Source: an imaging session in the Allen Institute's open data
# A neuron that seemed to learn, and the motor cortex around it

A thirsty mouse earned water through the brightness of one neuron in its motor cortex. Within five minutes that neuron had nearly doubled its signal. The note written on the day reads "nice learning" and wonders whether the cell is inhibitory.

Most or all of the doubling was optical. The cell was sliding into the focal plane of the microscope. Beneath that drift lie three groups of cells with different habits. The conditioned neuron and its partners appear to be continuously active and to quieten while the mouse drinks. A second group marks the start of licking, whether or not water comes. A third erupts in shared bursts, which tend to come when the brain shakes and nearly vanish late in the session.

## The system and the experiment

The upper layers of motor cortex mix excitatory pyramidal cells, which mostly fire sparsely, with inhibitory interneurons, many of which fire continuously. A brain–computer interface asks whether this network can find one arbitrarily chosen member and drive it harder. In other mice it can: the chosen neuron's activity roughly doubles within 40 trials while most neighbours change little (Daie and colleagues, 2026, bioRxiv preprint).

Here, calcium signals were imaged 112 µm deep in the primary motor cortex of an eight-month-old female mouse, near the top of layer 2/3. The field held the conditioned neuron and 238 other cells, though some of these may be dendrites. Nothing in the records identifies their types or says how much training the mouse had received.

On each trial a water spout withdrew and a tone sounded. The spout stepped back towards the mouse whenever the conditioned neuron was brighter than a threshold, faster for a brighter signal. If it arrived within 10 s, a lick released water. The next trial could begin only after the neuron had stayed below threshold for 0.2 s.

The mouse succeeded on all 107 trials in 20 minutes, although the spout's sensitivity was cut in six stages to less than a fifth of its starting value. The session summary shows success climbing from 50% to 100%, but its failures all belong to false starts in which no drive signal reached the spout. Success demanded little until the last few approaches, which took 8–10 s. At rest before the task, the neuron was already above threshold 78% of the time.

Response sizes below are percentages of a cell's mean brightness. From the second finding onward, the effect of focus has been removed unless stated.

## 1. The conditioned neuron brightened because the focus moved

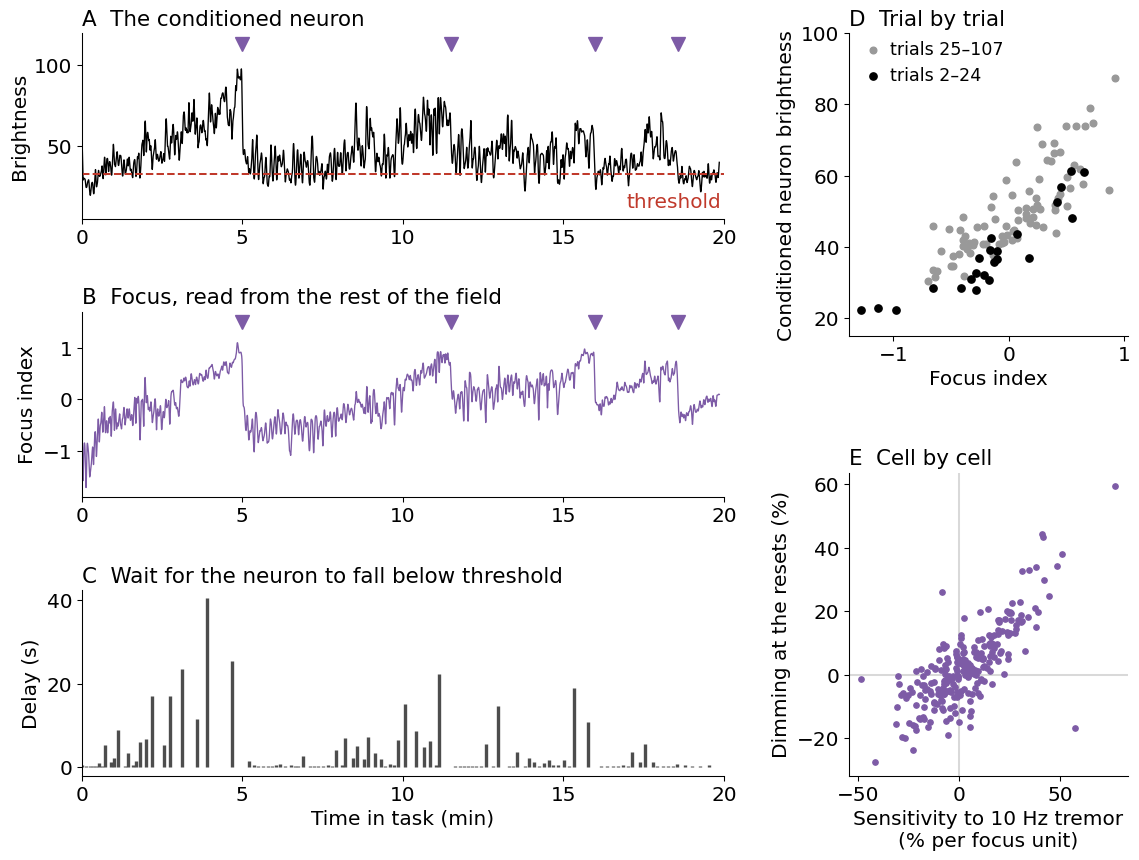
The neuron's signal during the spout's approach rose by 92% between trials 2–6 and trials 20–24, starting from a third below its earlier resting level. Then it abruptly halved. It climbed and collapsed three more times, losing 32–37% at each reset (panel A, triangles).

The whole field shared this sawtooth, but with mixed signs. At the resets, 50 cells dimmed by more than 10% and 31 brightened by as much, while the neuropil, the mesh of fibres between cells, changed by 4% or less. A shift in depth does this, because it carries some cell bodies into the thin imaging plane and others out. The pattern across the rest of the field therefore gives an index of focus, in which one unit is about one reset (panel B).

Opposing groups of excited and inhibited neurons could make a similar pattern. The deciding evidence is a faint tremor at 10–11 Hz, probably pulse or equipment vibration, which is too fast to pass readily through a cell body's calcium signal. Each cell's sensitivity to the tremor predicted its change at the resets, with a correlation of 0.76 (panel E). The conditioned neuron's brightness changed by 23 units per unit of focus during the tremor and by 24 across trials. One physical sensitivity thus explains both a flicker lasting a tenth of a second and a climb lasting minutes.

Only one other cell was more sensitive to focus. Allowing for a slow dimming of the whole field, the conditioned neuron followed the index from trial to trial with a correlation of 0.82 (panel D). The relation found in later trials predicted the whole of its early rise, give or take a third, which leaves little or nothing for learning.

The climb did not even need the task. In under three minutes of rest afterwards, the neuron brightened again by 84%, while 18 other monitored cells shifted in the pattern expected of the same drift.

The brightening also cost the mouse water. A neuron stuck above threshold blocks the next trial, and the median wait grew from 0.2 s to 24 s (panel C). Rewards fell from 9.5 to 2.0 per minute over the very trials that looked like learning. Three of the four resets came during such stalls, so my guess is that someone, or an automatic routine, refocused the microscope.

The mouse moved the focus too. A single lick displaced the tissue for about 0.15 s, and the onset of licking dimmed the conditioned neuron by 23%. Holding the jaw still should therefore have helped to move the spout. Depth motion is known to distort apparent links between neurons and behaviour (Ryan and colleagues, 2020, Journal of Physiology). Here it entered the reward rule itself. This concerns one session and does not overturn the learning reported in other mice.

## 2. The conditioned neuron quietens during drinking, along with eight partners

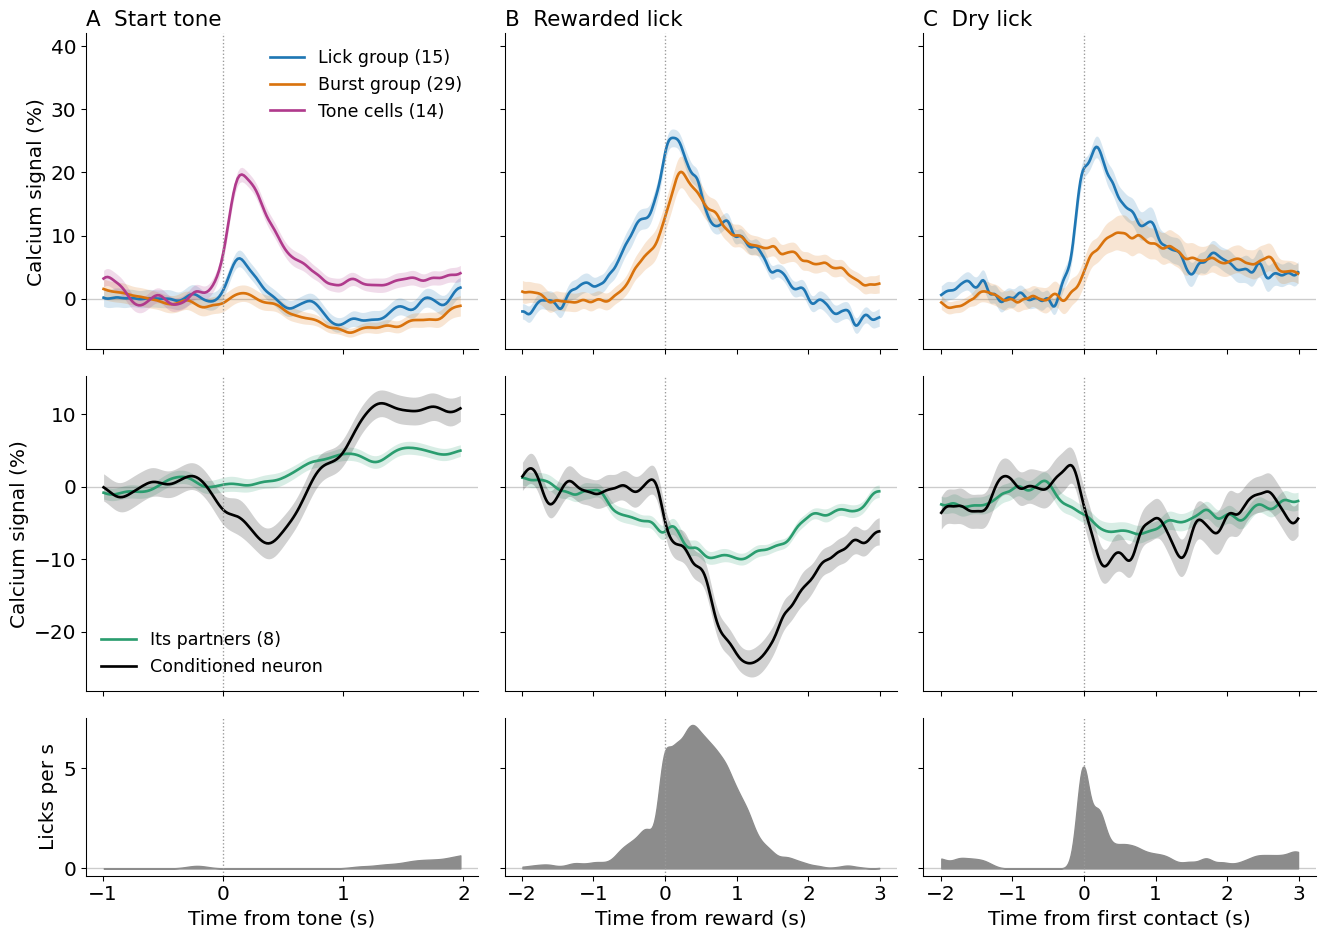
The top two rows show mean responses with their standard errors, and the bottom row shows licking. The conditioned neuron (black) behaved unlike a typical pyramidal cell. It was among the ten brightest cells, and its signal wandered above and below a high resting level. About 95% of the other cells had signals more dominated by upward peaks.

It rose by about 10% a second after the tone and held that level as the spout approached. The brief dip before this rise appears only once focus is removed, and may not be real. Its largest response was a fall during drinking. Between 0.7 and 1.7 s after reward it sat 22% below its approach level, and it recovered over the next two seconds. The neuropil fell by only 3%, so a general darkening of the tissue cannot explain this. After dry licks, which brought no water, the neuron fell by just 6%. Dry bouts were short, however, so either water or sustained licking could be what suppresses it.

Eight other cells fluctuated with it, at a mean correlation of about 0.2, whereas the average cell's was near zero. They were also bright and steady, and they fell by 9% during drinking. Two of them had the opposite sensitivity to focus, so shared motion is an unlikely link. The partnership was already present at rest before the task, with a correlation of 0.19.

A cell can show such a dip only if it was active beforehand. That fits the suspicion of a tonically firing interneuron. In whisker cortex, parvalbumin interneurons fire at high rates and fire less on trials in which the mouse goes on to lick (Sachidhanandam and colleagues, 2016, Cell Reports). These nine cells might likewise maintain inhibition during waiting and relax it during drinking. That identity is a guess, since no marker was recorded.

## 3. A smaller change in the neuron may be real

The conditioned neuron's pattern was weaker at first. Its contrast between approach and drinking averaged about zero in trials 2–20 and 24% afterwards, when it was positive on 80 of 87 trials. At matched focus, the neuron was also about 15% brighter after the first reset than before it. Both changes came at about the time the spout became much harder to move, as learning would predict.

Several things weaken that reading. With the effect of focus left in, the contrast was already 15–20% in the early trials and grew only to about 30%. The difference in level rests on allowing for the whole field's dimming, which reached about a third during the task. More than a dozen other cells gained contrast too, and as many lost it. The neuron gave no consistent response to the six cuts in spout sensitivity. Nor was it reliably more active while driving the spout than during long waits when its activity only delayed water, although those waits by definition favour high activity.

The neuron probably became more tightly tied to the cycle of waiting and drinking. Longer trials and a settling mouse could produce that through inputs the cell already had, without any synapse being singled out for reward.

## 4. A quarter of the cells respond at the rewarded lick, and fifteen mark the start of licking

The rewarded lick was the strongest regular event in this circuit. It activated 60 of the 238 cells (25%) and suppressed 12 (5%), where chance would give fewer than one. About a third of those activated belong to the burst group described below, which joined in on only some trials. A second later the balance was nearly even, with 32 cells above their earlier level and 26 below it.

Much of this response belongs to the movement. Dry licks activated 41 cells, and the pattern across cells resembled that for rewarded licks, with a correlation of 0.74. The clearest case was a coherent lick group of 15 cells (blue in the figure above). They rose by 22% for rewarded licks and 21% for dry ones, and even a lone lick raised them by 13%. Motion worked against this response, because the displacement caused by licking should dim 13 of the 15.

The lick group was halfway to its peak 0.05–0.1 s before the tongue touched the spout. It then adapted within the bout. By 0.7 s after a reward it had lost about half its response, while the tongue was still making five or six licks per second.

These cells therefore emphasise the launch of the action over its continuation. A plausible mechanism is a brief input at movement onset, after which brainstem circuits sustain the rhythm with less cortical involvement. The tongue starts moving before it touches the spout, so the timing cannot distinguish a command from a copy of one or from early sensory feedback.

## 5. Twenty-nine cells burst together

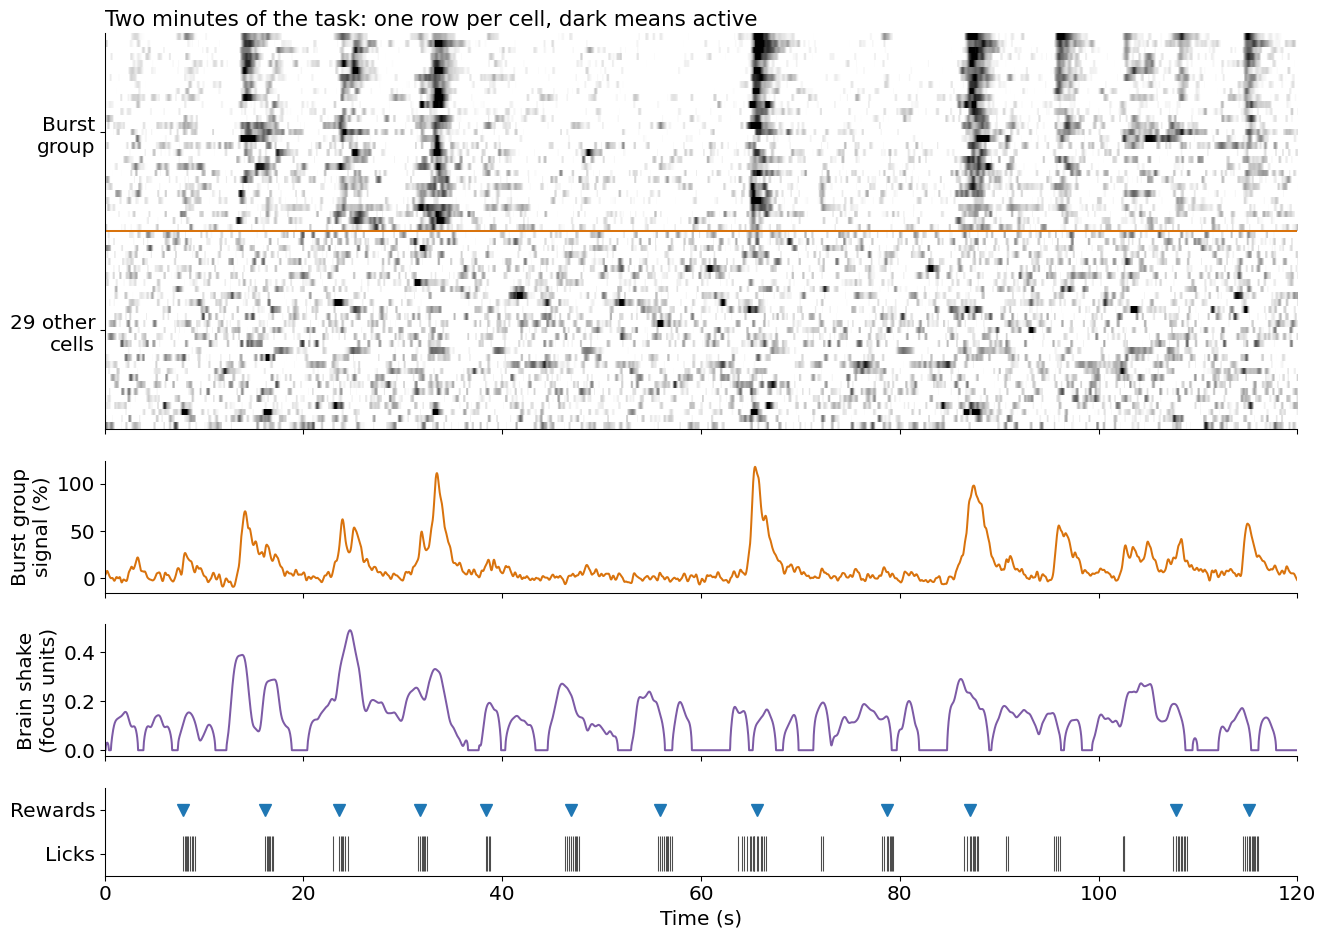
Most cells here were nearly independent, with a mean pairwise correlation of 0.01 outside the three groups. The burst group, 29 cells or 12% of the field, averaged 0.36. These cells stayed quiet for many seconds and then rose together. They produced 61 bursts during the task, typically 60% in amplitude and 1.4 s wide. A typical burst clearly recruited half the group but only 5% of ungrouped cells.

This session's training did not create the ensemble. In 93 s of rest beforehand, the same cells burst seven times and were correlated at 0.41.

Bursts clustered around rewards without needing water. Thirty fell around a reward, in windows covering only 18% of the time, yet most rewards brought none. About two-thirds of those thirty were halfway up before the water came, and dry bouts of three or more licks brought a burst about as often as rewards did. The group ignored lone licks and trailed the lick group by about 0.3 s. Sixteen bursts had no recorded lick within a second, although most of these came with the spout out of reach, when licks go undetected.

Bursts tended to come when the brain shook. Rapid jitter in focus, read from parts of the field that did not share the bursts, was about twice its usual size during bursts, including those without recorded licks. The bursts were not themselves optical artefacts: cells with opposite sensitivities to focus brightened together, even with the effect of focus left in. Shaking probably means that the mouse was shifting its body, although body movement was not measured directly. Some large bursts, such as the one at 65 s in the figure, came with little shake.

A shared input signalling vigorous movement or arousal would explain this behaviour. Interneurons that express vasoactive intestinal peptide (VIP) are candidates. They follow arousal and locomotion, and reward recruits most of them across the cortex early in learning (Szadai and colleagues, 2022, eLife). They inhibit other interneurons and so can release pyramidal cells. Against a simple version of that idea, the conditioned neuron, the presumed interneuron, was not silenced during bursts. Pyramidal cells tuned to a body movement would fit the observations too.

## 6. The bursts fade while the lick signal persists

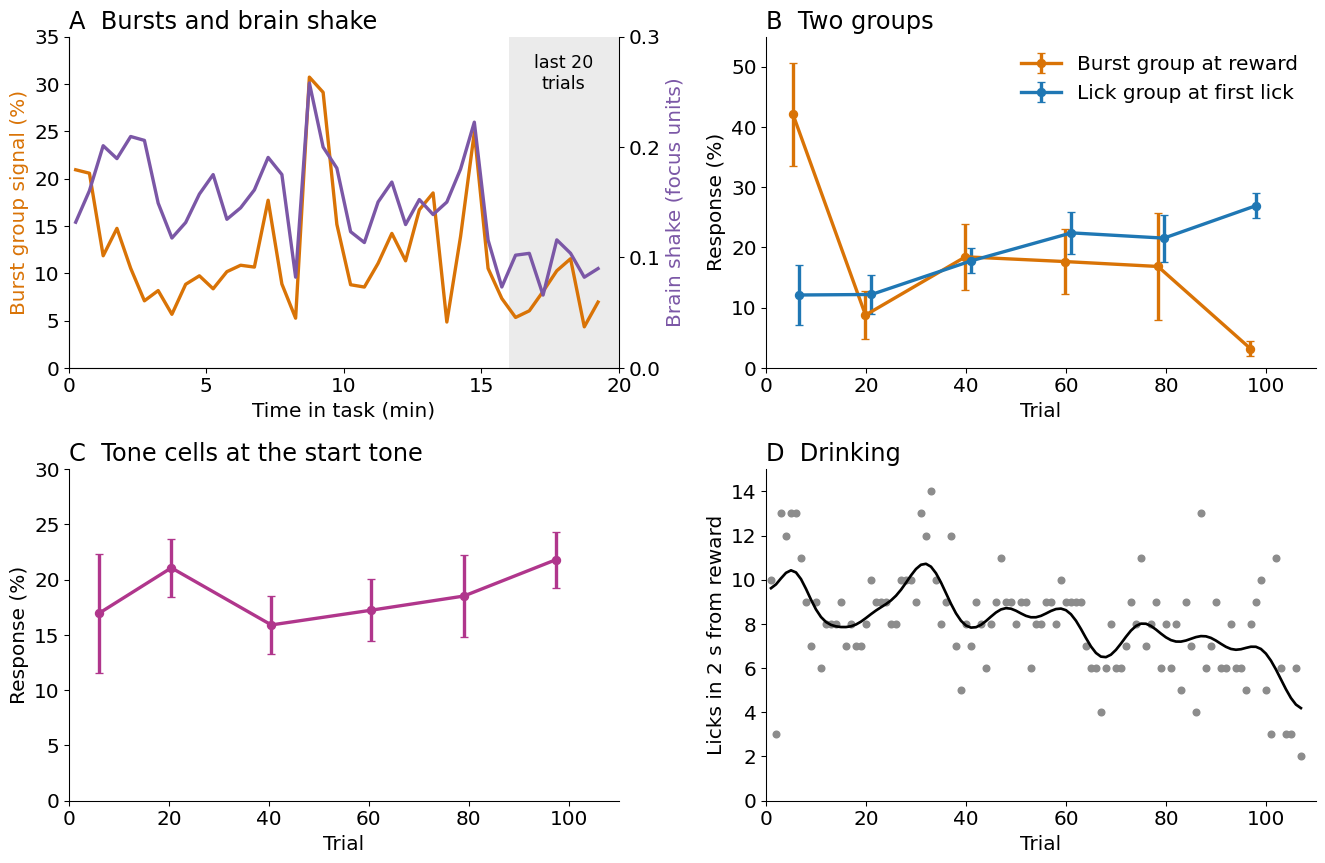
The burst group's activity rose and fell with brain shake through the session, with a correlation of 0.64 across half-minutes (panel A). Its response at reward fell in two stages, from 42% in trials 2–10 to 15% through the long middle of the session and 3% in the last twenty trials (panel B). Bursts accompanied 11 of the first 16 rewards, 19 of the next 71 and none of the last 20.

The late loss was not specific to reward. In that final stretch, bursts away from rewards also fell, from 2 to 0.5 per minute, and the shake dropped by 40%. The cells were still visible and able to respond, for the two bursts that remained were full-sized.

The lick group did not fade, and if anything grew. Over the same three periods its response to the first lick of each trial was 12%, 18% and 27%.

The whole field was unusually active at the outset. The average cell stood 22% and 16% above baseline at the first two rewards, against a few per cent at later ones. Most of that activity preceded the water, however. The field was already up by 13% and 19% just beforehand, once as imaging began and once as the mouse licked in anticipation.

By the end the mouse seemed to be losing interest. Between the first and last ten trials, licks per reward fell from 10 to about 6 (panel D), and the delay in collecting the water grew from 0.1 to 0.9 s. The spout's approach had also lengthened from 2 to 7 s.

The circuit thus carries one signal that reports an action however routine it has become, and another that probably depends on the animal's state. The early drop in bursts may reflect fading excitement, since the first working trials followed minutes of fruitless false starts. The late drop may reflect satiety or fatigue. Either could act through neuromodulators or simply through a calmer body, and this session cannot separate the two routes.

## 7. The start of a trial evokes a clear response, but the spout's steps do not

Fourteen cells (6%) responded at the start of a trial. They reached half their peak about 0.05 s after the tone and peaked at 0.14 s. The spout withdrew 0.18 s before the tone, so either event could be the trigger. These cells were not purely sensory. About a third belonged to the lick group, and together they rose by 12% at dry licks, so a facial movement at the cue might contribute. Unlike the bursts, their response did not fade. It measured 17%, 15% and 20% across thirds of the session (panel C above).

The spout's individual steps were the mouse's feedback about its own neuron. Yet across 367 steps taken away from the tone and the first lick, none of the 238 cells gave a detectable brief rise, although responses under about 5% would have been missed. Endings were also sparsely marked: only two cells switched on when a drinking bout stopped. If step-by-step feedback guides learning in this task, it reached these superficial cells weakly or went elsewhere.

About half the cells responded to none of the task events tested. They tended to be dim, so some responses will have been missed. Still, some 30–40 of them produced at least ten clear calcium transients. Those cells may follow something the task did not measure, such as movements of the limbs or whiskers.

## What this session adds

In this one mouse, the organised activity of superficial motor cortex seemed to follow the animal's own actions and state far more than the interface. Lick cells marked the start of a bout, the conditioned neuron and its partners then quietened, and the burst group joined in on a dwindling share of occasions. All three groups were already correlated at rest before the first trial. The task seems mainly to have recruited ensembles that already existed, while the conspicuous growth of the chosen neuron came mostly or wholly from its position under the lens.

